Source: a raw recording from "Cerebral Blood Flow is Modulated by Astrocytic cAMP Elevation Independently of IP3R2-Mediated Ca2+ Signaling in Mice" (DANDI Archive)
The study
The authors ask whether a rise in cAMP in astrocytes, which wrap brain vessels, changes vessel diameter, and whether this needs calcium release through IP3R2. In test mice, astrocytes express bPAC, an enzyme that makes cAMP under blue light. Control mice, IP3R2 knockouts, startle and whisker stimulation are comparisons.

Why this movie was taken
It is one of many recordings, not chosen for what it shows. It is from the comparison group for the bPAC mice: an awake male C57BL/6j mouse, 11 weeks old, given 1 s of blue light. Somatosensory cortex is seen from above with a one-photon macroscope. Left: fluorescence of Pink Flamindo in astrocytes (brighter when cAMP rises); vessels are dark and single cells are not resolved. Right: smoothed brightness change from the first 18 s, -12% (black) to +12% (white), mid-grey for none. The clip runs 0 to 119.2 s in 150 frames, about 0.8 s apart, each averaging 4 raw frames; it is an excerpt of a longer recording. Blue light is on from 18.9 to 19.9 s; an even flash then is light leaking into the camera. Blood volume, movement and bleaching also alter brightness; motion and bleaching are uncorrected. The scale is not recorded.

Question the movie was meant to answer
In a control mouse, does the astrocyte cAMP signal or the appearance of the vessels change around the blue-light pulse, and if so when and where?

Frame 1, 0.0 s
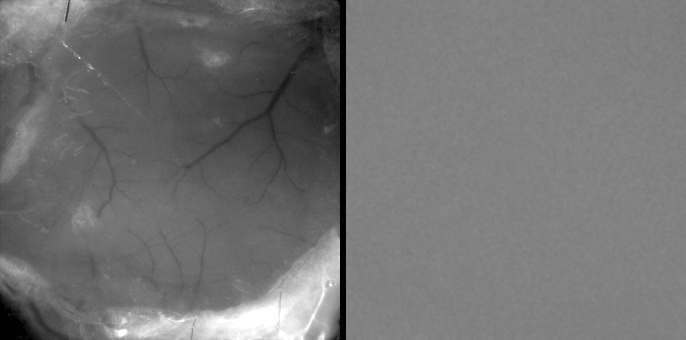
The astrocytes of this awake mouse's somatosensory cortex appear to be at rest, with cAMP near its pre-stimulus level: the change map is almost uniformly mid-grey, and the close-up shows only fine grain. This frame belongs to the baseline itself, so flatness here is partly expected.

Astrocytes tile the cortex and wrap its vessels with endfeet. Their cAMP is made by adenylyl cyclases, in other work often driven by noradrenaline acting on β-adrenergic receptors, and removed by phosphodiesterases. Pink Flamindo reports the pooled cAMP of many astrocytes as a diffuse glow. The branching surface vessels, a thick trunk with daughter branches and several thinner trees, stand out as dark because haemoglobin absorbs light and blood carries no sensor. Arteries cannot be told from veins here. The bright rim is probably bone or tissue at the window's edge, not high cAMP.

Smooth muscle sets arterial diameter, and the study asks whether astrocyte cAMP can influence it. This comparison mouse should lack bPAC, so the blue pulse has no introduced enzyme to drive. Any lasting response would instead suggest arousal, seeing the light, warming, or a blood-volume change, since extra blood can dim the sensor without cAMP falling.

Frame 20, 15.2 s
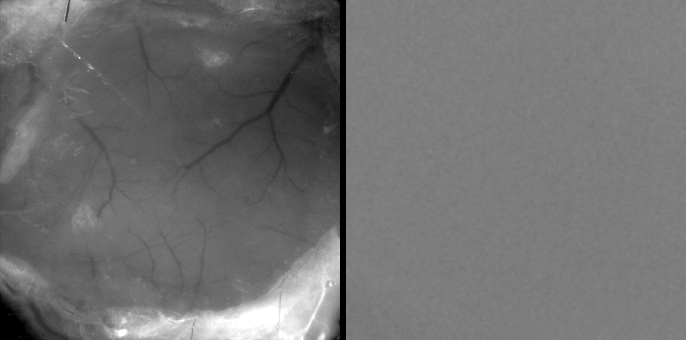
The astrocytes hold a steady cAMP level through the last seconds before the blue pulse: the Pink Flamindo signal between vessels stays within about 0.6% of its mean, with no patch that builds or spreads. The vessels are a little less quiet. At 7.2 s and again at 9.6 s faint dark traces follow the trunk and the left and upper trees for about a second, so blood briefly absorbed slightly more light (vessel contrast up by about 4 to 6%), and they are gone again by 15.2 s.

A steady signal means that cAMP production and breakdown are probably near balance in the pooled astrocytes, and it gives no sign of a strong arousal surge. The tissue dims slightly at the same moments as the vessels darken, so the faint whole-field flicker is probably mostly blood volume rather than cAMP cycling. No vessel visibly changes width. Bleaching has not yet produced an obvious decline, and because these frames fall within the 18 s reference period, slow drift would be partly averaged into the baseline. A response after the light would need to outlast the flash and exceed this flicker.

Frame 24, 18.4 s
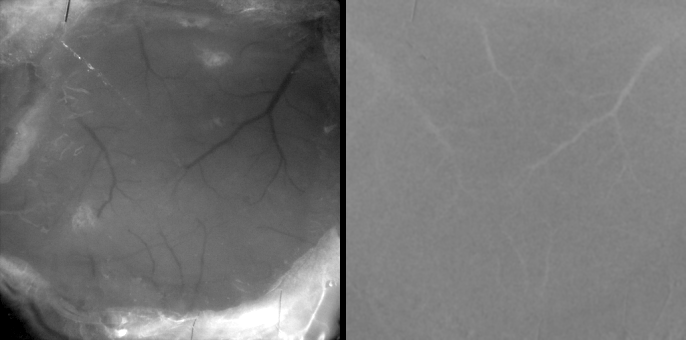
The cortical vessels begin to change before the blue pulse, so the light cannot have triggered it. Faint brightening along several trees appears by 16.8 s, is clear at 17.6 s and is strongest at 18.4 s, when the trunk, the upper tree and the thin lower vessels have lost about a sixth to a fifth of their dark contrast and the left tree about a tenth. The tissue between vessels lightens hardly at all.

This vessel-shaped pattern means less haemoglobin absorption, perhaps from reduced blood content or better-oxygenated blood, rather than a general astrocyte cAMP rise. Endfoot cAMP could contribute, but the sensor cannot separate it from blood here. Movement is an unlikely main cause: the brain shifts sideways by only a few hundredths of a vessel's width, and blurring strong enough to pale the vessels this much would make them look about a fifth wider, whereas none changes width by more than about 5%. The trunk does not narrow, so constriction is not shown for it. A spontaneous episode of arousal or movement by the mouse is a plausible trigger, though nothing shown reports its state; running in other mice first lowers the haemoglobin in large draining veins (PMC11931294).

Any later vascular change must be judged against this pre-light trend.

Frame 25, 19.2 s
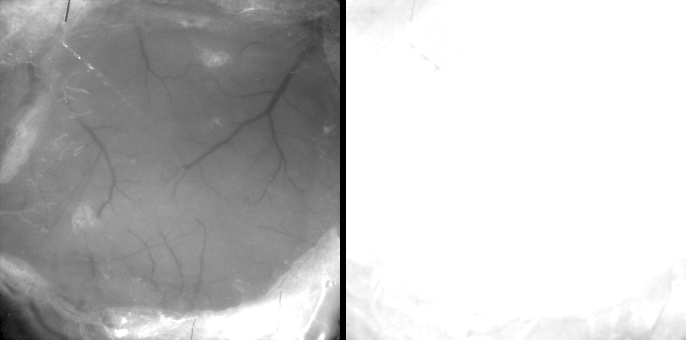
The astrocytes' cAMP cannot be read at this moment, because blue light is reaching the camera and swamping the Pink Flamindo signal. Almost the whole change map reaches its ceiling within one frame, and the blood-filled vessels, which carry no sensor, lift along with the tissue. The brightest structures, the rim and the bright marks near it, gain proportionally least, as expected if roughly the same amount of light is added everywhere (camera saturation may contribute at the rim). A cAMP rise would scale with the sensor present, and cAMP made by cyclases would probably build over seconds.

The surface vessels keep their branching and show no obvious change in width in the raw view, so there is no visible vascular response during the pulse, although smooth muscle would have had little time to act. The faint vessel-shaped brightening that preceded the light is now hidden; whether it continues, and whether astrocytes respond, can be judged only after the flash.

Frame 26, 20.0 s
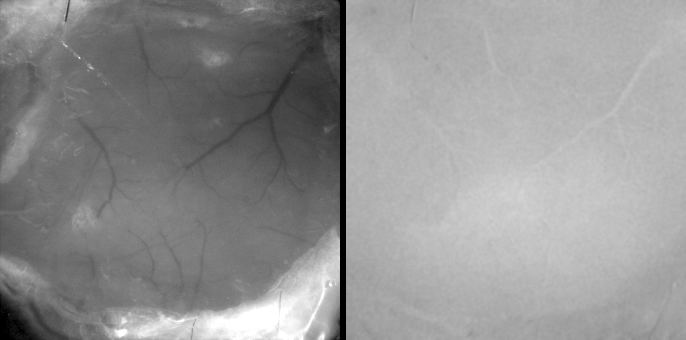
The flash is over and the astrocytes' signal can be read again, but it has not returned to baseline. Most of the cortex sits about 5 to 6% above it, with a broad, soft-edged brighter patch in the central and lower tissue, away from the thick trunk's root. A cAMP rise in many astrocytes could look like this, but leftover blue light within this averaged frame is the better explanation: the glow closely follows the spatial pattern of the leak one frame earlier, at a little over a third of its strength. Leaked light should vanish by the next frame, whereas cAMP should persist or build.

The vessel-shaped brightening is visible again along the thick trunk and the upper and left trees. Because it preceded the light, it is probably the same loss of haemoglobin absorption continuing, although leftover light would also raise dark vessels proportionally most. The vessels show no clear narrowing or widening in the raw view, so no light-evoked vascular response is established.

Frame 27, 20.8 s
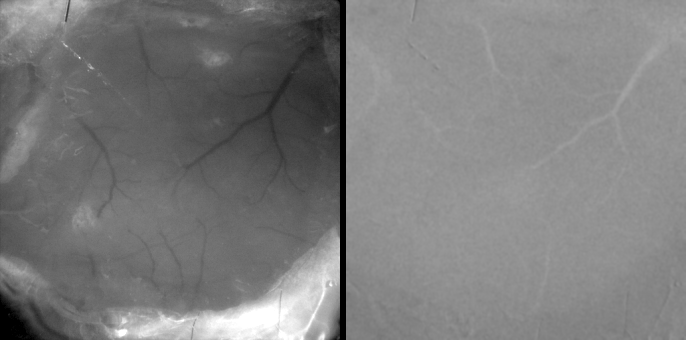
The broad glow over the central and lower cortex has collapsed within one frame, so astrocytes probably had not raised their cAMP widely there. cAMP would be expected to take seconds to be cleared by phosphodiesterases, so most of the earlier glow was leftover blue light. The tissue still sits about 1.7% above baseline, which is more than any flicker before the pulse, and a small patch by the far tip of the trunk is about 0.4% brighter than its surroundings. Lower capillary blood content, matching the pale surface vessels, could raise the tissue. Light can also act on the sensor: some mApple-based sensors brighten for a fraction of a second after blue light without their ligand (PMC11095934), and Pink Flamindo is built from mApple, though in cultured cells without bPAC blue light raised it little (PMC5544736). A small cAMP rise cannot be excluded from this frame.

The vessels' brightening remains without leaked light, so leakage cannot explain it. It stands out along the trunk, its daughters and the upper tree, where about a sixth of the dark contrast is missing, and more weakly on the left tree and a thin lower vessel. It began before the pulse, so less haemoglobin absorption continuing is the best reading; no vessel clearly narrows, and slight movement is too small to produce it.

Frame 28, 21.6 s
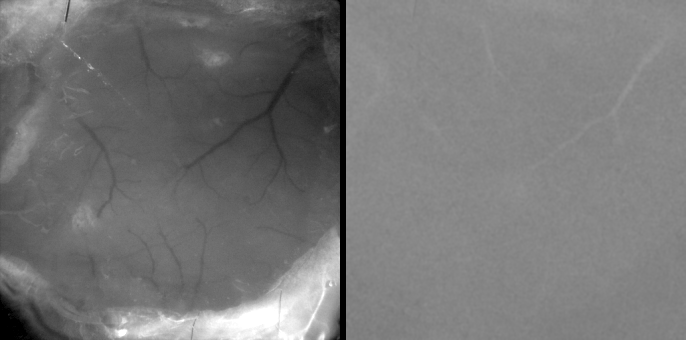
The vessels are starting back toward their earlier state: the brightening along the trunk, its daughters and the upper tree weakens within one frame by roughly a third, though it is still plain, and the thin lower vessel's trace is almost gone. If less blood had been absorbing light, this partial fading would mean that blood content is beginning to recover as vessels refill. The fine surface marks' traces fade too, so the brain had shifted slightly as well, but by far too little to draw the vessels.

The astrocytes show no growing cAMP rise about 2 s after the pulse. The tissue between vessels has dropped further, to about 0.7% above baseline, just above the earlier flicker, and the small bright patch at the trunk's far tip is weaker. Falling signal so soon after the light is the opposite of cAMP building up, which fits a mouse without bPAC; the remaining excess could be low capillary blood or a brief effect of light on the sensor. A slower response remains possible. The vascular episode began before the light, so it gives no evidence of a light-evoked response.

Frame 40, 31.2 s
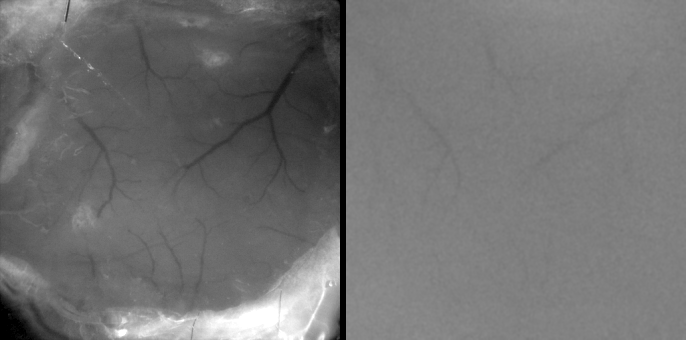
The vessels have overshot their reference state and now absorb more light than before the pulse. They are still pale at 22.4 s, and the brightening is nearly gone by 23.2 s except toward the trunk's root. By 24.0 s the left tree, the thin lower vessels and the far part of the trunk are already darker than baseline (contrast up by about 5 to 15%), while the root and the upper tree are only back at it. The darkening persists, and by 31.2 s it includes the upper tree.

More haemoglobin, from slight dilation or refilling, would explain dark traces confined to vessels; a cAMP fall in astrocytes should be broader. The order suggests that some trees refill before others, as arteries and veins might. No width change is clear, and the image hardly shifts.

The tissue between vessels stays about 0.7 to 1% above baseline until 23.2 s, while the small patch at the trunk's far tip fades out, then falls to near baseline. It rises once more, to about 1% at 28.8 s, and is back by 30.4 s. The astrocytes thus show no lasting cAMP rise 11 s after the light. The vascular swing could be an arousal-related episode that began before the pulse. A light contribution cannot be excluded from one trial, because strong blue light alone dilates surface arterioles in mice without opsins (PMC5290324).

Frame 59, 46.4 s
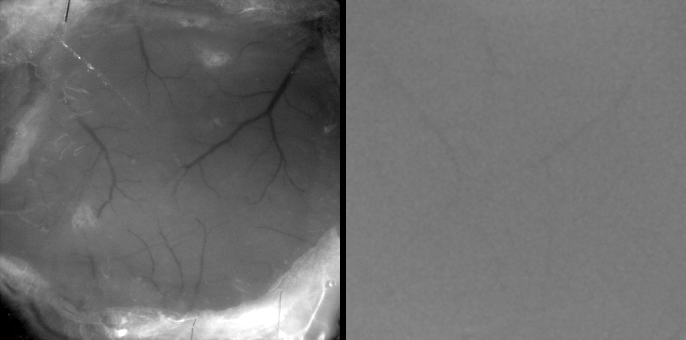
The vessels' extra light absorption waxes and wanes rather than growing, so their blood content is probably fluctuating around a slightly raised level. The dark traces of 31.2 s persist to about 35 s, vanish at 36.0 s and briefly reverse at 36.8 s, when the trunk toward its root is faintly pale and the tissue rises by under 1%. They return by about 38 s along the trunk and the upper and left trees, deepen around 39 to 40 s and remain faintly at 46.4 s. Slow vasomotion, in which smooth muscle rhythmically changes its tone, could do this, but these sparse swings do not establish a rhythm. The image hardly shifts, and no vessel visibly widens or narrows in the raw view.

The astrocytes still show no cAMP rise 27 s after the pulse. Instead, the tissue between vessels has dimmed almost evenly, by about 0.8%. Slow sensor bleaching is a simple explanation for the gradual part, while the sharper dip at 40.0 s, which partly recovers as the vessels lighten, is more likely capillary blood. The absence of a delayed rise further weakens the slower response left open earlier, and fits astrocytes without bPAC.

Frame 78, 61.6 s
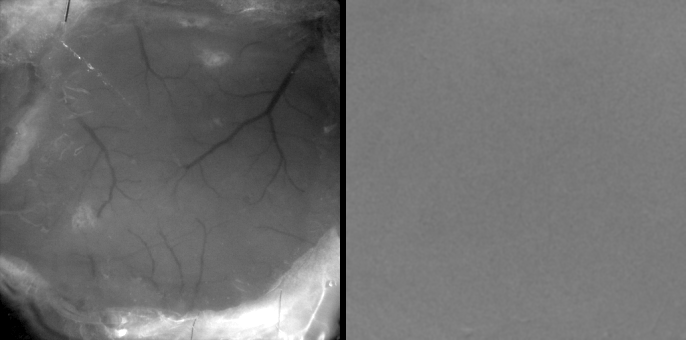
The vessels' blood content fluctuates more sharply here, with a clear pale episode. The dark traces lift at 52.0 s, and at 52.8 s the trunk, the left and upper trees and the thin lower vessels are all bright, having lost about a tenth of their dark contrast. This persists at 53.6 s, is fading at 54.4 s, and turns dark along the trunk, upper and left trees by 56.8 s. A second, weaker paling at 58.4 to 59.2 s is strongest near the trunk's root, and at 61.6 s little vessel pattern remains. Just before the main episode, at 49.6 to 50.4 s, the lower end of the left tree alone brightens while the other trees stay dark.

This pale-to-dark sequence resembles the one around the pulse but comes 33 s after it. Smooth muscle, or brief emptying of veins, could act within seconds; no vessel clearly changes width, and the image does not shift with the vessels.

The tissue rises as the vessels pale, darkens with them at 56.8 s and recovers to about baseline at 59.2 s. Such reversals cannot be bleaching, and fit capillary blood changing along with the surface vessels; a cAMP dip and recovery this fast is less likely. The astrocytes show no sustained or localised cAMP rise 42 s after the pulse.

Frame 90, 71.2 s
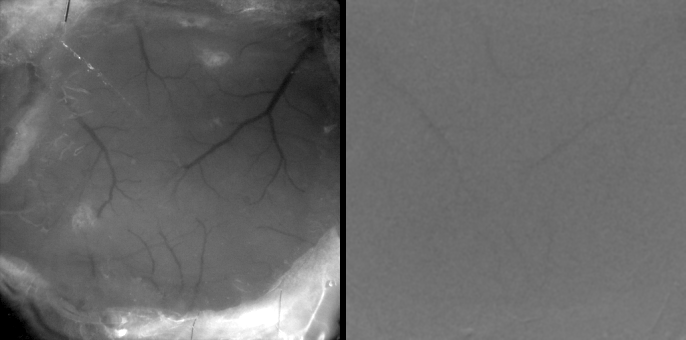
The vessels take on more blood again at the end of this interval, probably another swing of the fluctuation already described. Dark traces appear weakly on the left tree and thick trunk at 64.8 s and 68.0 s, then give way at 68.8 to 69.6 s to slight paling of all the trees. By 71.2 s dark traces are clear along the left tree, trunk and upper tree. Smooth muscle relaxing briefly, and so letting more haemoglobin in, could act this fast, and the uneven spacing still does not establish a vasomotion rhythm. No vessel visibly widens in the raw view.

The tissue between vessels darkens with them, by about 1% from 69.6 s, as it did at 56.8 s, so capillary blood probably rises too. Lamp dimming alone would lower everything by the same fraction and leave no vessel pattern, but the bright rim falls by less than half as much as the cortex. Astrocytes show no cAMP rise 51 s after the pulse, and dimming this quick is more likely blood than falling cAMP.

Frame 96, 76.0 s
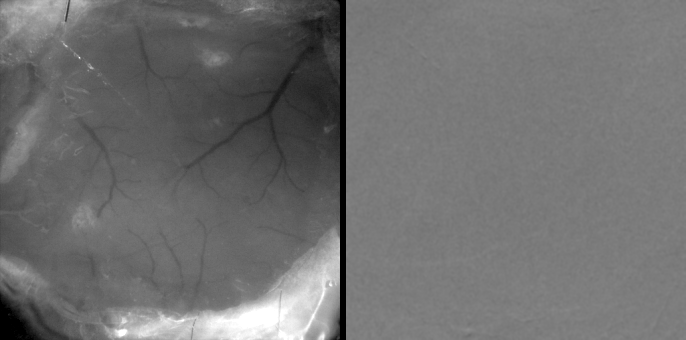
The vessels give up the extra blood they had taken on, probably as smooth muscle regains tone and haemoglobin absorption falls back to, and slightly past, its reference level. The return is uneven: the dark traces weaken at 72.0 s, strengthen again at 72.8 s along the left tree, trunk and thin lower vessels, persist on the left tree at 73.6 s, and are gone from 74.4 s, when the trunk is if anything faintly pale. No vessel visibly narrows in the raw view.

The tissue between vessels recovers with them, from about 1.6% below baseline to about 0.5% below by 76.0 s. This reversible dip again argues against bleaching as its cause, and fits capillary blood draining as the surface vessels do. The brain is no more displaced than before, so movement does not explain the change.

The tissue's brightening is not good evidence of an astrocyte cAMP rise: it only undoes the earlier dimming, and it is broad, without a growing patch. Some 56 s after the pulse, the astrocytes still show no response distinguishable from these blood-like fluctuations.

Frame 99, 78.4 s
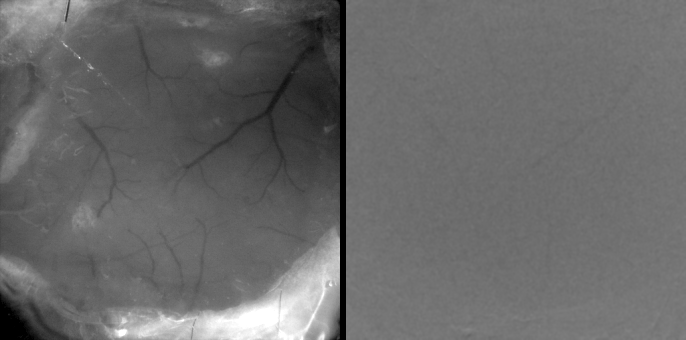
The cortex appears to be refilling with blood again, about 2 s after the last episode had cleared. The tissue between vessels stays about 0.4% below baseline at 76.8 s, drops to 1.4% below by 77.6 s and is slightly darker still at 78.4 s. Dark traces appear at 77.6 s along the thick trunk, the left and upper trees and the thin lower vessels, and are fainter at 78.4 s on the trunk and lower vessels while the left and upper trees hold. No vessel visibly widens in the raw view.

Surface vessels and tissue therefore change together, with the vessels starting to lighten while the tissue is still falling. Capillary and surface blood rising together would explain this. Lamp dimming alone would leave no vessel trace and should lower the bright rim by at least as large a fraction, but the rim falls only about half as much. A fall in astrocyte cAMP could contribute, but the onset within about a second makes it less likely. The astrocytes show no cAMP rise 58 s after the pulse.

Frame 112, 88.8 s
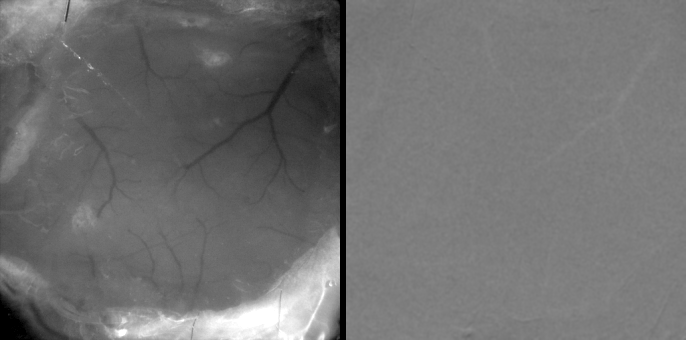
The surface vessels swing the other way, from slightly extra light absorption to clearly less than at baseline, probably because they hold less blood. Their dark traces are gone by 79.2 s and little vessel pattern remains through 86.4 s. At 87.2 s bright traces mark the trunk, left and upper trees and thin lower vessels. They peak at 88.0 s, when the trunk and upper tree have lost about a seventh of their dark contrast, and by 88.8 s they are fading on the trunk and upper tree and largely gone on the left tree. Slight constriction or venous emptying could do this. No vessel visibly narrows, and the image does not shift or blur enough to draw the vessels.

This resembles the episode before the pulse and comes about 70 s after it, which supports spontaneous vascular events that need no blue light.

The tissue stays about 1.2% below baseline as the vessels brighten at 87.2 s, then rises to about 0.7% below at 88.0 s and 0.3% below by 88.8 s. A general astrocyte cAMP rise would not spare the tissue first, and that late, even recovery is within the earlier fluctuations, so no cAMP response is evident.

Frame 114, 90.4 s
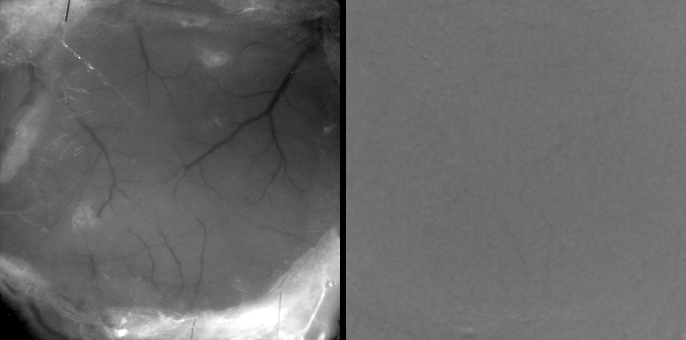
The cortical vessels refill within about 2 s of their pale phase, probably as smooth muscle relaxes again. The bright traces on the trunk and upper tree are gone by 89.6 s, when the left tree is faintly dark, and by 90.4 s a faint dark trace follows the far part of the trunk, with others along the thin lower vessels. This rapid reversal shows that the low-blood state at 88.8 s was brief, though no vessel visibly widens in the raw view.

The tissue between vessels dims in two steps, at 89.6 s and 90.4 s, from near baseline to about 1.6% below it. Capillary blood rising with the surface vessels fits. A change in the lamp is a weaker alternative, because the bright rim falls only about half as much as the cortex, and nothing suggests a focus change. Falling astrocyte cAMP is less likely at this speed, since earlier dips of this kind reversed within seconds. Astrocytes show no cAMP rise 70 s after the pulse.

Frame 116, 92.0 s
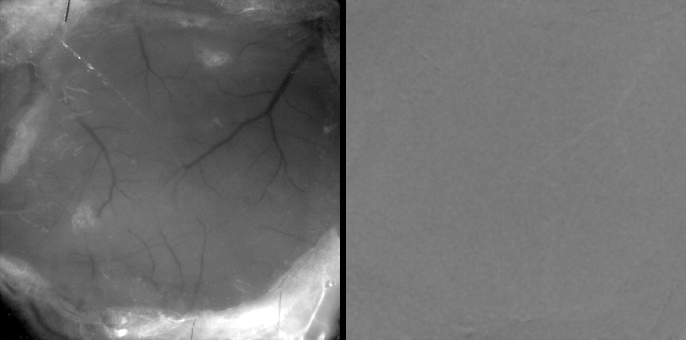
The large vessels swing back to absorbing slightly less light than at baseline, so the refilling seen at 90.4 s lasted only a second or so. The dark traces on the trunk and the thin lower vessels are gone by 91.2 s, and by 92.0 s a faint bright trace follows the trunk and upper tree. No vessel visibly narrows in the raw view.

The trunk has now gone from pale to dark to pale in about 3 to 4 s. That is fast but not out of reach for vessel tone: in awake mouse cortex, spontaneous dilations can last only 1 to 2 s, within slow oscillations of about 0.1 to 0.5 Hz (PMC11023696). Whether muscle tone, changing venous pressure or breathing drives these swings cannot be told here. Movement is a poor explanation, because the brain does not shift with the vessels.

The tissue between vessels brightens evenly in two steps, from about 1.6% to 0.5% below baseline. This only undoes the preceding dip, so it probably reflects capillary blood. No patch exceeds baseline, so the astrocytes show no cAMP rise 72 s after the pulse.

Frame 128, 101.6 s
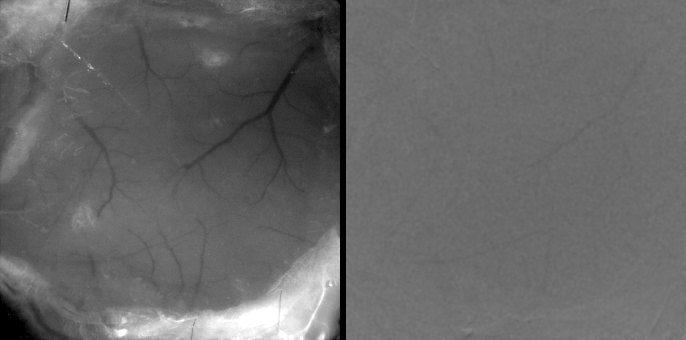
The cortical vessels and the tissue between them gain and lose light absorption together, in swings about 3 to 5 s apart, ending with the clearest blood-like darkening of this interval. The trunk is faintly pale at 96.8 s and again at 100.0 s, when the tissue is near baseline; its far part is faintly dark at 98.4 s, when the tissue dims. By 101.6 s dark traces mark the trunk, parts of the upper and left trees and a thin vessel crossing the lower cortex, and the tissue is about 1.9% below baseline, so several vessels and probably the capillaries hold more blood. No vessel visibly widens.

Swings at this pace are within the range of spontaneous vessel-tone changes reported in awake mice (PMC11023696). Pulse or breathing, too fast to resolve in these averaged frames, could also contribute. Lamp flicker could dim the tissue but would not draw vessels, and the brain is not displaced along with the swings.

The tissue only dips and returns, never exceeding baseline as a patch, so astrocytes show no cAMP rise about 82 s after the pulse.

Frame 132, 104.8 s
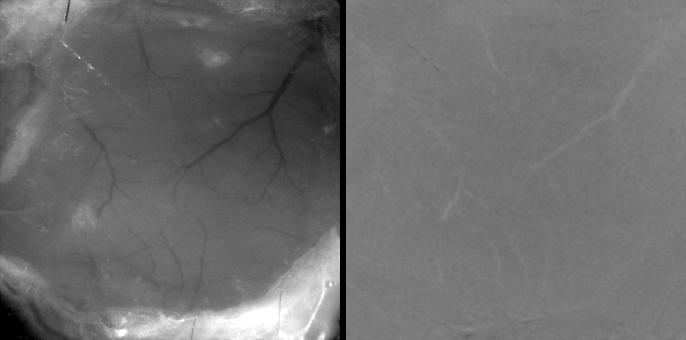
The cortical vessels pass from holding slightly more blood than at baseline to apparently holding less, in a pale episode about as strong as the one at 88.0 s and still growing. Their dark traces weaken by 102.4 s and are almost gone by 103.2 s. A faint bright trace then marks the trunk and, most sharply, the lower end of the left tree at 104.0 s. By 104.8 s the trunk and upper tree have lost about a seventh of their dark contrast, and the left tree and thin lower vessels are bright as well. A swing built over about 3 s across separate trees could be smooth muscle constricting or large veins emptying, perhaps during spontaneous arousal.

No vessel clearly narrows, so constriction is not shown. A bright surface mark leaves a dark trace as the vessels brighten, but its contrast falls only 2 to 3%; blurring strong enough to pale the vessels would fade it more and would visibly widen the vessels.

The tissue between vessels rises evenly, from about 1.9% to 1.0% below baseline, without a patch, so astrocytes show no distinct cAMP rise 85 s after the pulse. An endfoot contribution cannot be separated from blood.

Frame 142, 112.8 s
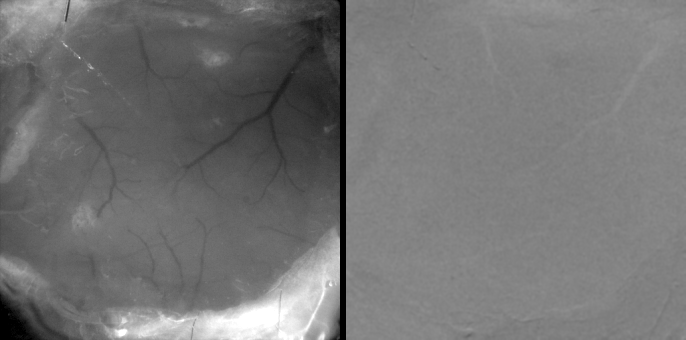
The surface vessels reach their palest and then slowly recover, so their blood content is probably returning toward baseline. The brightening is most widespread at 106.4 s, reaching the trunk's daughters, upper and left trees and thin lower vessels, with nearly a fifth of the dark contrast missing from the trunk and upper tree. The end of the left tree is back to normal by 108.8 s and the thin lower vessels by about 112.0 s, while the trunk and upper tree hold most of their pallor until 111.2 s and are still faintly pale at 112.8 s. No vessel visibly changes width.

This staggered recovery over about 6 s suits slow venous refilling or muscle tone, with some trees ahead of others. Traces of the fine surface marks persist while most vessel traces fade, and the brain's small wobble is only a few hundredths of a vessel's width, so movement is not the explanation.

The tissue between vessels fluctuates between about 1% below baseline and baseline, reaching about 0.2% above it by 112.8 s as the vessels fade. No patch builds, so astrocytes show no distinct cAMP rise 93 s after the pulse.

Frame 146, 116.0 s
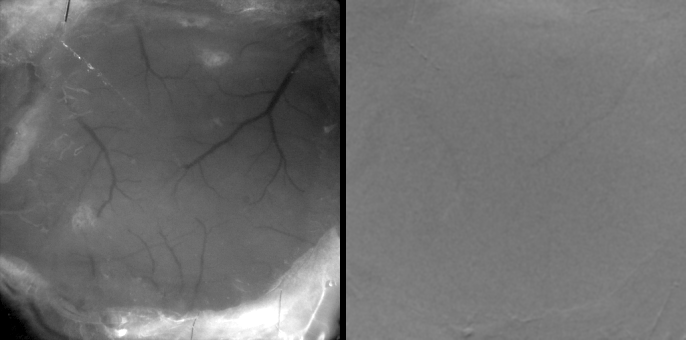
The surface vessels overshoot baseline as their pale phase ends, probably taking on slightly more blood as vessels refill. At 113.6 s the left tree and the thin lower vessels are already darker than baseline (contrast up by about 6 to 9%), while the trunk's root and the upper tree are still faintly pale. The far part of the trunk is darkest at 114.4 s and stays faintly dark to 116.0 s, while the left tree weakens. No vessel visibly widens, and the brain is not displaced further.

The episode around the pulse also went from pale to dark, with the same order: left tree, lower vessels and far trunk first, root and upper tree later. Its recurrence here without blue light weakens the case that the light caused the earlier overshoot, and favours a spontaneous vascular or arousal cycle.

The tissue between vessels dims evenly over about 3 s to about 0.9% below baseline. Capillary blood rising with the surface vessels fits best, although bleaching or a small cAMP fall could add to it. Astrocytes show no cAMP rise 96 s after the pulse.

